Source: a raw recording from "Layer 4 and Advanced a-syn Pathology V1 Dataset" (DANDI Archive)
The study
Alpha-synuclein preformed fibrils, which seed Lewy-like aggregates, were injected into mouse primary visual cortex (V1). Neuronal calcium was then imaged in vivo, in layer 4 at 3-6 months and in Thy1-jRGECO1a mice at an advanced stage, 11-13 months.

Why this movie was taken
It is one of many recordings in the collection, not chosen for what it shows. It is a visual stimulation run (labelled DG, read as drifting gratings) in a live Thy1-jRGECO1a mouse, 12 months after injection; whether it received fibrils or was a control is not stated. Two-photon imaging shows jRGECO1a, a red calcium indicator in excitatory neurons that brightens when they fire; it does not label aggregates. Left: fluorescence, fixed contrast. Right: dF/F in the same field against each pixel's 30th percentile, black 0% to white +41%; fine speckle is noise and embossed edges are tissue motion. The clip covers 0-59.6 s in 150 frames, from raw frames 344-943 of 1500 (10 Hz), 4 averaged per frame, about 0.4 s apart. Frames were rigidly aligned (up to 4 px) and smoothed over time and space, so single spikes are not resolved; bleaching was not corrected. Stimulus times and scale are not recorded; the picture may be rotated or mirrored.

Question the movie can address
Which cells or areas change in calcium signal during the run, when, and are the changes local or shared across the field?

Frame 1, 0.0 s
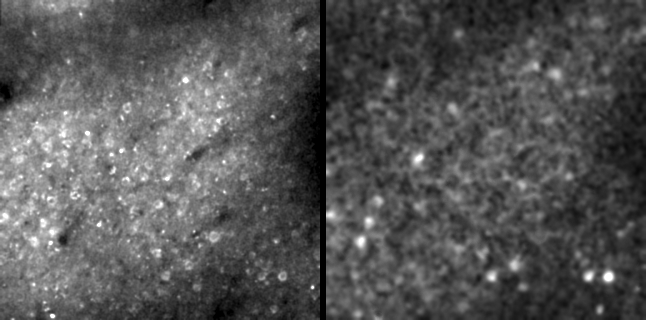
The excitatory neurons of this mouse's visual cortex, probably in the upper layers, carry jRGECO1a in their cytoplasm, so many cell bodies appear as rings around an unlabelled nucleus. Between them lies neuropil, the mesh of dendrites and axons that gives the diffuse glow, and the dark gaps and streaks are probably blood vessels, which lack indicator and shade tissue beneath them.

When a V1 neuron spikes, calcium enters through voltage-gated channels and binds the indicator. In other Thy1-jRGECO1a lines the signal in V1 halves within 0.1-0.2 s once a response ends (PMC6181368), so a cell that stays bright for a second or more is probably still firing. Drifting gratings normally recruit cells tuned to their orientation and direction, while arousal and locomotion can shift activity across the population. The run asks how these neurons respond a year after injection; neither aggregates nor this animal's treatment can be read from the signal.

At this moment strong firing is sparse but the tissue is not quiet. Around ten compact, soma-sized spots stand out in dF/F, including a close pair and a short row of three, over neuropil that is itself raised, about 12% above baseline. These cells have probably fired recently, on top of a signal shared across the field, part of which could be early brightness not yet lost to bleaching. Whether a grating drives them cannot be told from one frame. Resting brightness in the fluorescence image reflects expression and depth as well as calcium, so a bright ring is not necessarily an active cell.

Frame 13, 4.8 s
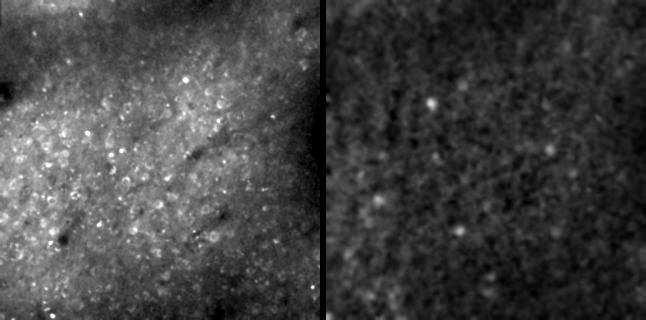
The excitatory neurons are firing in short, separate bouts, over a weaker signal shared across the tissue. The close pair active at the start stays bright at 0.8 s and has largely faded by 1.6 s, as expected once spiking stops and calcium is cleared. Other somata then take over: one neuron brightens at 1.6-2.4 s and fades, while another above it peaks at 2.0-2.4 s, dips, then returns at 4.0-4.8 s. Near the dark vessel, a neuron active at 0.0 s lights up strongly again at 3.6-4.0 s and is quiet by 4.8 s, so some cells are repeatedly recruited.

The neuropil swells and ebbs across the whole field at once: it crests at 0.4 s at about 16%, sinks to half that by 2.0 s, crests again at 3.6-4.0 s at 12%, and is below 7% by 4.8 s. The cell rings stay equally sharp through both swings, so focus drift is unlikely. This probably reflects shared synaptic input or a change in arousal. In other work neuropil answers gratings more reliably than the cell bodies within it (PMC5519560), but without stimulus times neither rise can be assigned to a grating.

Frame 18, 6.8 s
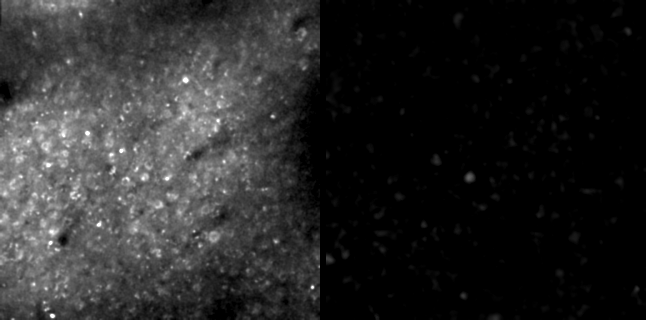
The excitatory neurons keep handing activity from one sparse set of cells to another. The neuron bright at 4.8 s fades over the next second while a nearby soma brightens at 5.2-5.6 s and is nearly quiet by 6.0 s, so their bouts overlap without being synchronous. A central neuron then begins to respond at 5.6 s and is strongly bright at 6.0-6.4 s, with its cell body also brightening in raw fluorescence. This probably reflects a burst of spikes whose calcium builds up faster than it is cleared. A neighbour shows a weaker, longer signal, while most surrounding somata stay low.

By 6.8 s the diffuse signal drops sharply, to or below baseline almost everywhere. The loss is about a tenth of the field's fluorescence since 6.0 s, and it is greater where indicator is brighter. The compact stable spots keep their full contrast against their surroundings, which lower laser power or lost focus would have reduced. A pause in shared input to the neuropil, with its calcium clearing, therefore fits better than an instrument fault. The central neuron still stands out but by only half as much as at 6.4 s, so its own calcium is clearing too.

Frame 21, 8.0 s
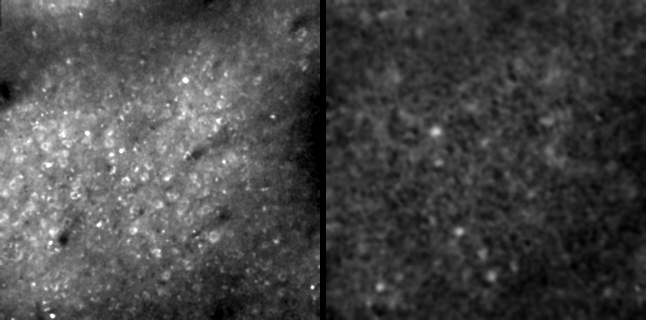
The visual cortex neurons come back into view with a different active set, over a calcium signal that rises across the whole field. dF/F stays at or below baseline almost everywhere at 7.2 s, then neuropil climbs through 7.6 and 8.0 s. Several somata emerge with it: one above the centre is faint at 7.6 s and the brightest by 8.0 s, and a few below it strengthen over the same interval. These cells stand above the shared rise, so they have probably just fired.

The central neuron no longer exceeds its surroundings once the background recovers, so its calcium has probably cleared and its bout is over. A weak spot beside its former position may be the neighbour seen earlier.

The recovery is strongest in the brightest neuropil, and the compact stable spots hold the same contrast before and after it, so neither laser power nor focus explains it well. Shared synaptic drive or arousal is more plausible. The crest also comes about 4 s after the last one, near 4.0 s, as repeated gratings could produce.

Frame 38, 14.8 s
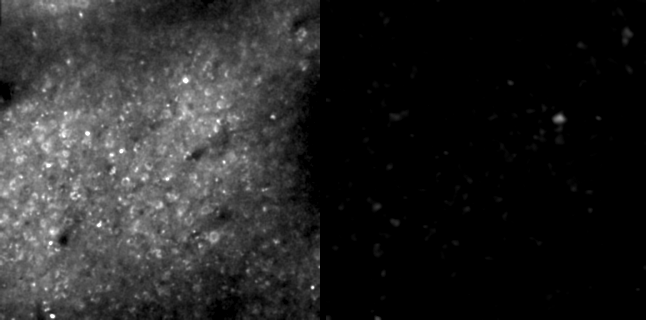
The excitatory neurons continue in brief, mostly non-overlapping bouts while the shared calcium signal swings beneath them. The brightest cell at 8.0 s is quiet by 9.2 s, although its neighbour is still raised, and the neuropil has sunk. A cell near the dark vessel and a distant one are active at 10.4 s. From 11.2 to 12.8 s the neuropil rises broadly, again centred about 4 s after the previous crest, and at 11.2 s one soma and a close pair stand out. By 12.4 s the signal is patchier and stronger on one side of the field. Local groups of neurons and their inputs may add to the global drive there, though the tissue also shifts slightly at that moment.

At 14.8 s the diffuse dF/F again drops out almost everywhere. One soma that began to brighten at 13.6 s and peaked at 14.0-14.4 s still stands out, but it is already dimming relative to its surroundings. It probably fired just before the drop, and its calcium has not yet cleared. The drop resembles the one roughly 8 s before, two of the shorter cycles, which favours a shared pause in input that recurs.

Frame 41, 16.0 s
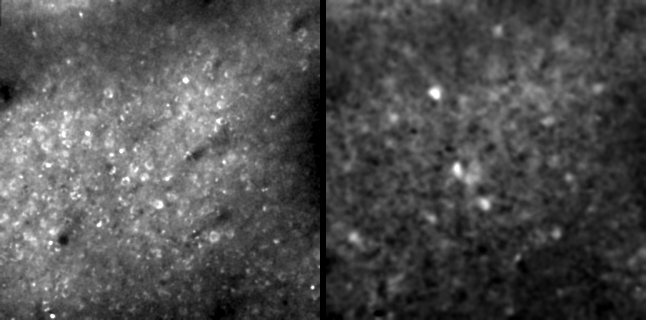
A new set of excitatory neurons fires as the shared signal returns, and the cells join at different times. The neuron active at 14.8 s has almost faded by 15.2 s, while a soma above the centre is just detectable with the background still low. That soma is strongly bright at 15.6 s and stays so at 16.0 s, leading most of its neighbours. Two somata near the centre follow more slowly, weak at 15.6 s and bright by 16.0 s, beside a broader, dimmer cell. Several also brighten in raw fluorescence, so these are local calcium rises rather than background recovery alone.

The neuropil repeats the earlier sequence: about 0.8 s at or below baseline, then a climb over two frames. As before, compact stable spots keep their contrast while the diffuse signal swings by some 15%, and the swing is larger where indicator is denser, so it probably lies in the neuropil's calcium. The timing, with deep troughs 8 s apart and a smaller swell between, suggests input paced by the run. Gratings may be recruiting these cells.

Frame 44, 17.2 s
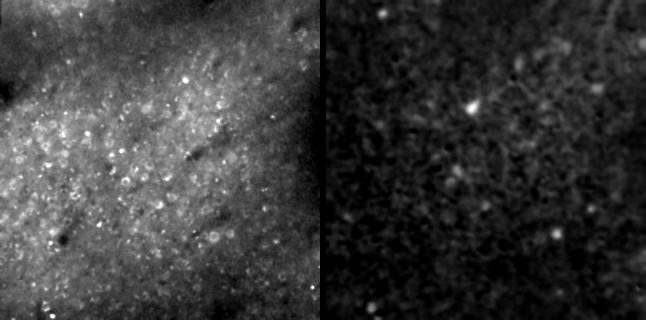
The shared calcium signal crests and drains away while the excitatory neurons pass activity to new cells. Neuropil is highest at 16.4 s, drops at 16.8 s and is low by 17.2 s, with slightly more signal remaining on the upper side of the field. This graded, uneven fall fits input subsiding and calcium being cleared. The crest continues the series of broad rises about 4 s apart, but it is higher than the last two, so successive inputs are not equally effective, as gratings of different direction might be.

Individual neurons keep their own timing. The soma above the centre fades sharply by 16.4 s, just as an adjoining cell joins the bright central neuron; that pair stays active through 16.8 s and is dim at 17.2 s. Another soma appears at 16.8 s and stays bright as the neuropil falls, so it has probably fired independently of the shared signal.

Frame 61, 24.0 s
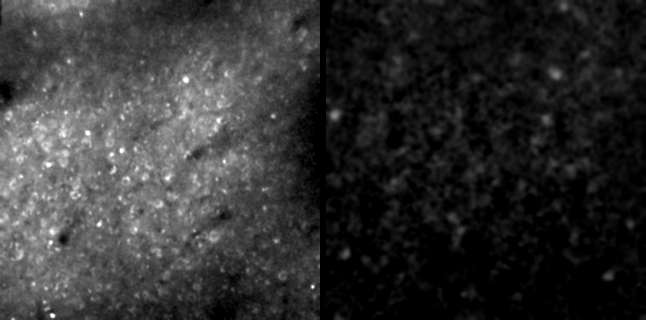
The shared signal keeps swelling and ebbing, more weakly, while a local group of excitatory neurons fires for longer than most earlier bouts. The soma bright at 17.2 s is quiet by 18.4 s, when two others stand out, and these are gone by 19.6 s. On one side of the field, two neurons are then active at 19.6 s and remain raised through 21.6 s as neighbours join, so they have probably fired repeatedly. A neuron at the edge of the field rises with them and peaks at 21.6-22.0 s.

Neuropil makes only small rises, at 18.8 s and 21.2 s, then slides over 1.6 s to below baseline at 22.8 s. This low is gentler in onset than the previous two, which fits fading input. It comes about 8 s after the last deep one, so the timing seems tied to the run. The edge neuron and one of the longer-lasting pair still stand out, so their calcium outlasts the drop.

By 24.0 s the return is weaker than at 16.0 s, with only faint somata. A different grating could recruit fewer of these cells, but several rings look less distinct, so a focus shift may contribute.

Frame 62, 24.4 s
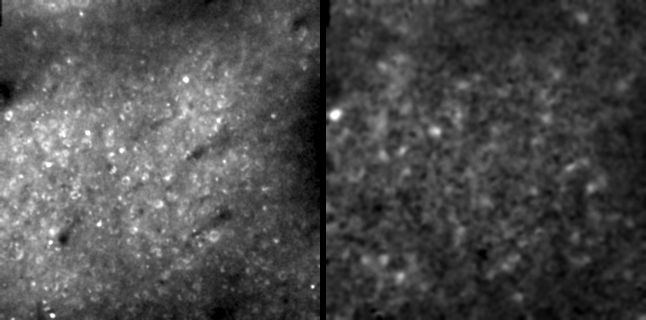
The shared calcium signal now makes a strong return, and a different set of excitatory neurons emerges with it. Neuropil rises from 2% to 9% across nearly the whole field within 0.4 s, so the weak recovery at 24.0 s was the start of a larger crest. It follows the small rise at 21.2 s by somewhat under 4 s and continues the series of shared swells.

A neuron at the field's edge, already raised at 24.0 s, becomes the brightest cell and also brightens in raw fluorescence, so it has probably fired a burst. Another soma rises from near background to stand out clearly, and a small cluster farther away strengthens. Meanwhile, three somata visible at 24.0 s fade towards their surroundings even as the background climbs. These opposite changes point to local spiking and clearance on top of a common input, perhaps a grating response.

The somatic rings do not sharpen as the signal climbs; if anything they lose a little contrast against the brighter neuropil. A returning focal plane is therefore a poor explanation for the rise.

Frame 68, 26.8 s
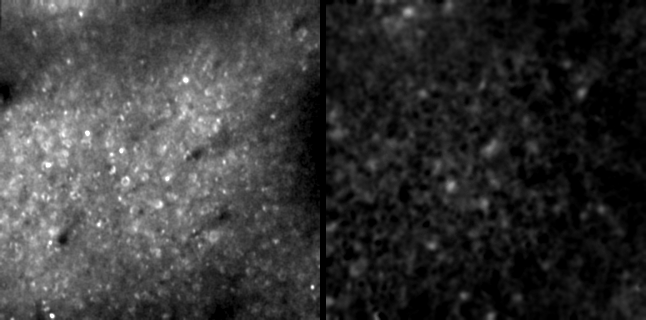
The shared calcium signal crests and then drains in steps while the excitatory neurons keep relaying activity. Neuropil peaks at 24.8 s, about 8 s after the last high crest with only a small rise between them, drops by 25.2 s, holds at a middling level through 26.0 s and is low by 26.8 s. This decline is slower than the one after 16.4 s, so the swells repeat in timing more closely than in size or shape. Lingering input or arousal could explain the longer tail.

The edge neuron has faded by 24.8 s, as several somata near it brighten together over a locally raised neuropil, probably sharing input. That group weakens over the next second. Farther away, one soma is strongest at 25.2 s and nearly gone by 26.0 s. A central neuron starts weakly at 25.6 s, peaks at 26.0-26.4 s and is fading by 26.8 s. Its ring also brightens in raw fluorescence, and its rise runs against the sinking neuropil, so it probably fired a burst of its own late in the cycle.

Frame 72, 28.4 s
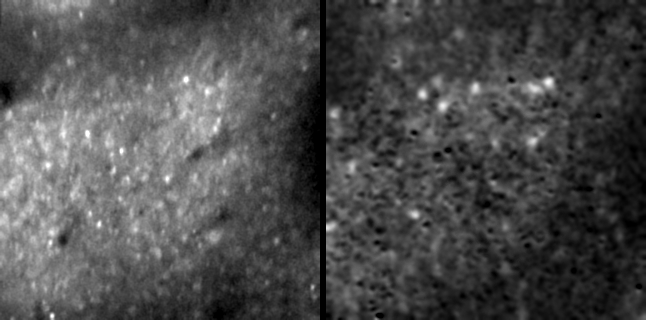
The excitatory neurons begin another staggered set of bouts, and then the tissue itself moves. The central neuron that was fading at 26.8 s is gone by 27.2 s. Over the same time, an elongated signal nearby sharpens into a compact spot, and two distant somata rise while the neuropil is low; one fades by 28.0 s and the other is still bright at 28.4 s. Two neighbouring somata on the other side strengthen from 27.2-27.6 s to 28.0 s. These rises begin while most rings are still crisp, so they are probably local spiking.

From 28.0 s the neuropil lifts broadly and crests at 28.4 s, 3.6 s after the last crest, which fits the roughly 4 s spacing of the shared swells. At the same time the rings blur and are mostly lost. The brain has probably shifted in depth or moved during the averaging, perhaps because the mouse moved. Running can raise V1 activity in other work, but arousal, stimulus drive and the changed focal plane cannot be separated here. The somata newly bright at 28.4 s are therefore uncertain, and the dark pits probably mark displaced bright cells rather than inhibition.

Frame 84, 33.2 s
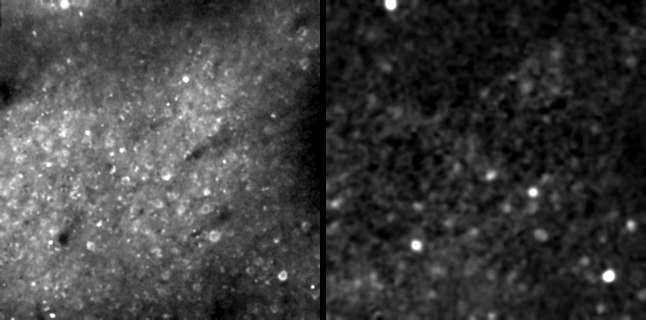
The excitatory neurons keep firing in staggered bouts as the tissue settles, over a shared signal that stays raised instead of dropping out. Neuropil dips to 6% at 29.6 s, holds at 8-9% from 30.0 to 31.2 s, then eases to about 6% by 33.2 s with a slight bump at 32.8 s. No deep trough occurs, so the shared swells persist in shallow form over a higher floor. Movement, perhaps with arousal, may have lifted that floor or masked the troughs.

One soma bright during the blur at 28.4 s stays active through 31.6 s and another lasts to 29.2 s, so at least some of the cells I called uncertain were really active. A neuron right of centre is raised at 29.2 s, lost at 30.8 s when rings soften slightly, then bright from 31.6 to 33.2 s, probably through renewed or sustained spiking. Late on, a peripheral neuron strengthens between 32.4 and 33.2 s and more than doubles its resting fluorescence; it sits exactly where one of the close pair fired at the start, so it is probably the same cell firing a second strong burst. Another flares at the field's edge. Both brighten while neuropil is easing, so they probably respond to more selective drive.

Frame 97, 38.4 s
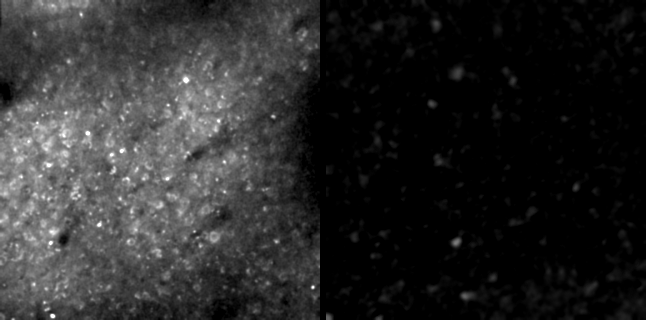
The excitatory neurons pass activity through another set of cells, then the shared signal sinks almost to nothing. The edge neuron flaring at 33.2 s is nearly quiet soon after 34.0 s, and the peripheral neuron fades more gradually, as expected as spiking stops and calcium is cleared. A central neuron, weak at 34.8 s, peaks at 35.6-36.0 s with a short tapering extension, possibly a proximal dendrite, and is faint by 37.6 s. It occupies the place of the central neuron that was bright at 16.4 s, so it is probably the same cell recruited again. Another soma lower in the field stays raised from 34.8 to 37.6 s, outlasting the falling neuropil, so it probably fired repeatedly.

Neuropil rises broadly to a crest at 35.6 s, about two 4 s cycles after 28.4 s, and is already falling at 36.0 s. It then declines stepwise to baseline or below by 38.4 s. The somata remain visible in fluorescence and the rings stay sharp, so lost focus is unlikely. This slow decline fits subsiding input followed by calcium clearance.

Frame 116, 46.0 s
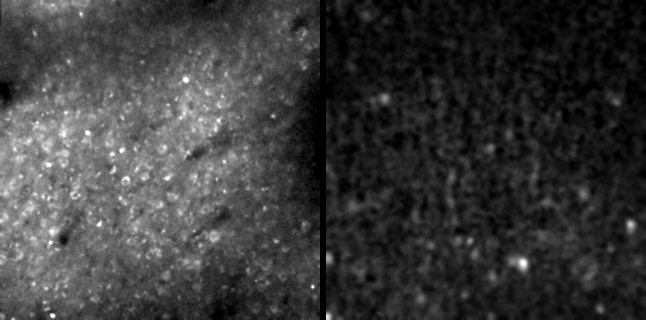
The shared signal falls into its deepest trough so far and rebounds, while the excitatory neurons keep firing in scattered bouts until one cell settles into a much longer one. At 38.8-39.2 s diffuse fluorescence is about 8% below baseline everywhere, yet one neuron brightens from 38.8 s to a peak at 39.2-39.6 s, in raw fluorescence too, so it fires through the trough. Stable spots keep their contrast, which argues against a laser or focus change.

Neuropil then rebounds to a crest at 40.0 s, stronger on the upper side, and several somata brighten with it. This is about 4 s after the crest at 35.6 s, so the shared rhythm persists. It sinks again to a lesser trough at 43.2 s, with a slight lift on the lower side at 42.4 s, and lifts by 45.6 s, most on the lower side. Regional inputs could produce this patchwork, though slight tissue tilt could mimic it.

One soma is active at 40.0-41.6 s and two central ones between about 41.2 and 42.8 s. A neuron lower in the field first stands out at 43.2 s, is strongest near 44.4 s and is still bright at 46.0 s beside a dimmer neighbour. Because it rises while the neuropil is nearly dark, it has probably fired repeatedly on its own drive. It lies where one of the long-lasting pair fired near 21 s, so it is probably that cell again.

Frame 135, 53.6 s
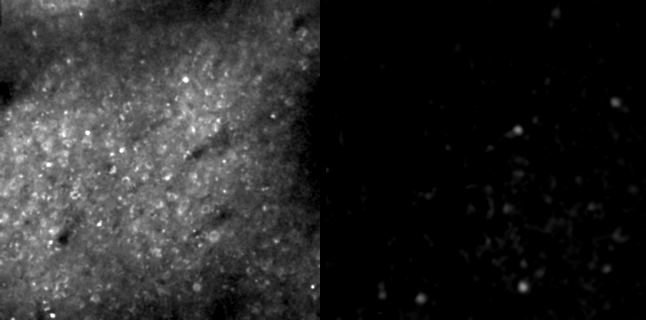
The shared calcium signal drops out again and recovers only weakly, while individual excitatory neurons keep firing over a quiet background. At 47.2 s dF/F is at or below baseline almost everywhere, about 4 s after the last low, though the rings stay sharp and the stable spots keep their contrast. This loss is spread more evenly over dim and bright tissue than earlier ones, so some stray light lost from the detector could add to falling neuropil calcium. Just before, at 46.8 s, a central neuron still stands out clearly. Neuropil returns faintly and in patches, cresting at only 2% at 48.8 s, then stays low.

The long-bout neuron is lost in the trough but reappears weakly at 48.4 s, is strongest at 50.0-50.4 s, and is almost gone by 51.2 s. It probably resumed spiking. A central neighbour is active at 48.4-49.6 s. An upper neuron fires as the trough ends, at 47.6-48.4 s, is lost at 49.6 s, and fires again more strongly from 50.4 to 52.4 s, brightening in raw fluorescence too.

By 53.6 s that cell is quiet and several somata lower in the field stand out over slightly raised neuropil. The rings are as sharp as before, so this change of cells is probably a change in firing.

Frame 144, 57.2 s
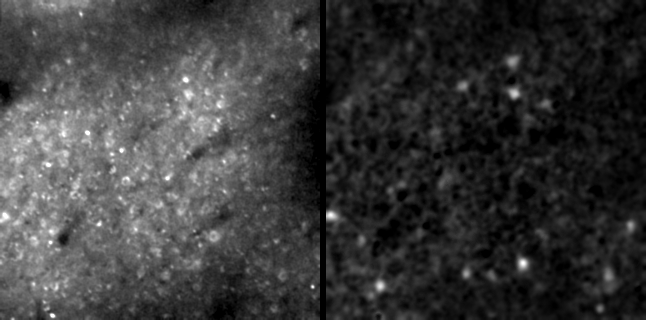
The excitatory neurons hand firing between neighbours over a nearly silent background, then the shared signal returns. The brightest lower soma at 53.6 s fades by 54.8 s, while the cell just above it, already raised at 54.0-54.4 s, strengthens through 56.8 s and is still bright at 57.2 s. That cell is in the position of the earlier long-bout neuron, so one neuron is probably being driven again and again. Near the dark vessel, another repeated responder appears at 54.8 s, peaks at 55.2 s and is dimmer by 56.0 s, as expected of a short burst followed by calcium clearance. An edge neuron bright from 54.8 to 56.0 s gives way to a different edge cell at 56.8 s.

Neuropil is low at 55.2-56.0 s, then lifts across the field and crests at 56.8-57.2 s, about two 4 s cycles after the small crest at 48.8 s. This supports a timed shared input, perhaps a grating response. However, the rings soften at the same time and dark pits suggest displaced cells, so motion may inflate the lift. A group of upper somata rises with it; one clearly brightens in raw fluorescence, so it has probably fired.

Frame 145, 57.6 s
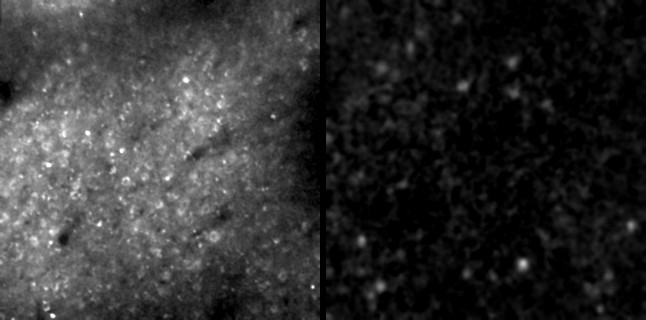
The shared calcium signal drains from the neuropil while several excitatory neurons keep their own activity. Neuropil dF/F falls within 0.4 s to near baseline across most of the field, less than a second after the lift at 56.8 s. The drop resembles the quick fall after the 16.4 s crest, so a brief shared input may be ending, perhaps a grating response. However, most dark pits vanish and the rings sharpen at the same time, suggesting that the displaced tissue is returning and that part of the earlier lift was motion.

The long-bout lower neuron stays bright and a distant neuron remains raised, probably because both have fired recently enough to retain calcium. Among the upper group, one soma holds its signal while its brighter neighbour fades sharply, also in raw fluorescence, so their bouts are ending at different times. The edge cell drops from about 38% to 9% above baseline. The signal halves within 0.1-0.2 s in other Thy1-jRGECO1a mice (PMC6181368), so calcium clearance after firing stops is fast enough to explain this, although the returning tissue may also have moved it.

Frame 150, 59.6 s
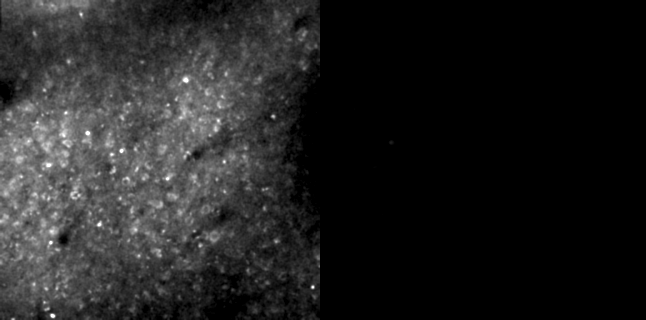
The shared signal keeps falling until the excitatory neurons and neuropil alike sit at or below baseline, so the drop at 57.6 s was the start of a larger decline. It bottoms out at 59.2-59.6 s, about 12% below baseline in raw fluorescence, lower than any earlier trough. Its timing, about 12 s after the low at 47.2 s, fits three of the 4 s cycles, so it may be another pause in shared input with calcium clearing from the neuropil.

Somatic rings remain sharp and the stable bright spots keep their full contrast, which argues against defocus or lower laser power. The loss is spread more evenly over dim and bright tissue than in the earliest troughs, however, so stray light leaving the detector could deepen it, and slow bleaching would add to any late low.

The lower soma outlasts most neighbours, standing out through 58.4 s and barely detectable at 58.8 s, as its calcium clears. A faint central soma and a pair near the edge also show at 58.4 s. Their loss by 59.2 s cannot prove they stopped firing, because the falling background would hide weak signals. The lone speck at 59.6 s is too small and brief to call a response.

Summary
Excitatory neurons in this mouse's visual cortex fire in brief, sparse bouts, over a weaker neuropil signal that probably pools input and dendritic calcium. Spiking loads each cell with calcium and jRGECO1a brightens; in other Thy1-jRGECO1a mice it halves within 0.1-0.2 s once a response ends (PMC6181368), so bouts of a second or two imply continued firing. About ten somata stand out at 0.0 s, and different sets follow, with some cells returning. One lower neuron is active around 21 s, then at about 43-47, 48-51 and 54-58 s.

The shared signal swells about every 4 s, with crests of unequal size, the clearest at 0.4, 3.6-4.0, 8.0, 16.4, 24.8, 28.4, 35.6, 40.0, 45.6 and 57 s. Between some crests it falls below baseline, at about 7, 15, 23, 39, 43, 47 and 59 s. The lows near 7, 15 and 23 s happen to lie 8 s apart. Tissue moves near 28 s, and the signal then stays raised until about 33 s.

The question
The movie answers this partly. Changes are both local and shared. Local activity is clear: single somata brighten and fade on their own schedules, as at 39.2 s, when one neuron fires through a field-wide trough, and at 43-44 s, when the lower neuron strengthens over dark neuropil. Shared changes are also clear, with broad rises and near-uniform troughs. In the five deepest and final lows tested closely, and at 23 s, compact stable spots keep nearly all their contrast while the field loses 12-17% relative to the levels around them. Reduced laser power or defocus is therefore unlikely, and falling neuropil calcium is favoured, although light reaching the detector could add to some, especially at 47 and 59 s. Input, arousal and movement still overlap. Without stimulus times, no cell can be called grating-responsive, and nothing here shows an effect of alpha-synuclein.

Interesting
1. The shared signal recurs at about 4 s, keeping its phase through all three thirds of the clip. Three other recordings of this dataset, two of them from this mouse, show spectral peaks at 4.0 s, strong in two and weak in one, so the run's timing is a more likely source than one animal's physiology. Grating input could drive it, since neuropil follows gratings more reliably than somata in other work (PMC5519560). I am fairly confident of the rhythm and less so of its cause. Aligning it to the stimulus log, recording with the laser off, and repeating with a blank screen would separate neural from optical contributions.

2. Several neurons fire while neuropil is low, including those at 39.2, 43-44 and 54-56 s, and the start times of local brightenings show no clear 4 s lock. This could mean selective input or intrinsic excitability that is only loosely tied to the surrounding network. I am moderately confident of the decoupling. Neuropil-corrected traces, with running and pupil records, compared between fibril and control mice, would test whether pathology changes it.

3. Some compact spots stay bright in fluorescence throughout, even at 59.6 s, with little matching dF/F. They could be indicator accumulated in lysosomes, which is known for jRGECO1a (PMC4846379, PMC6181368), age-related lipofuscin, or cells with high resting calcium or expression. Their persistence is clear, but their identity is a guess. Spectral imaging, and matched histology for LAMP1 and phosphorylated alpha-synuclein, could identify them.

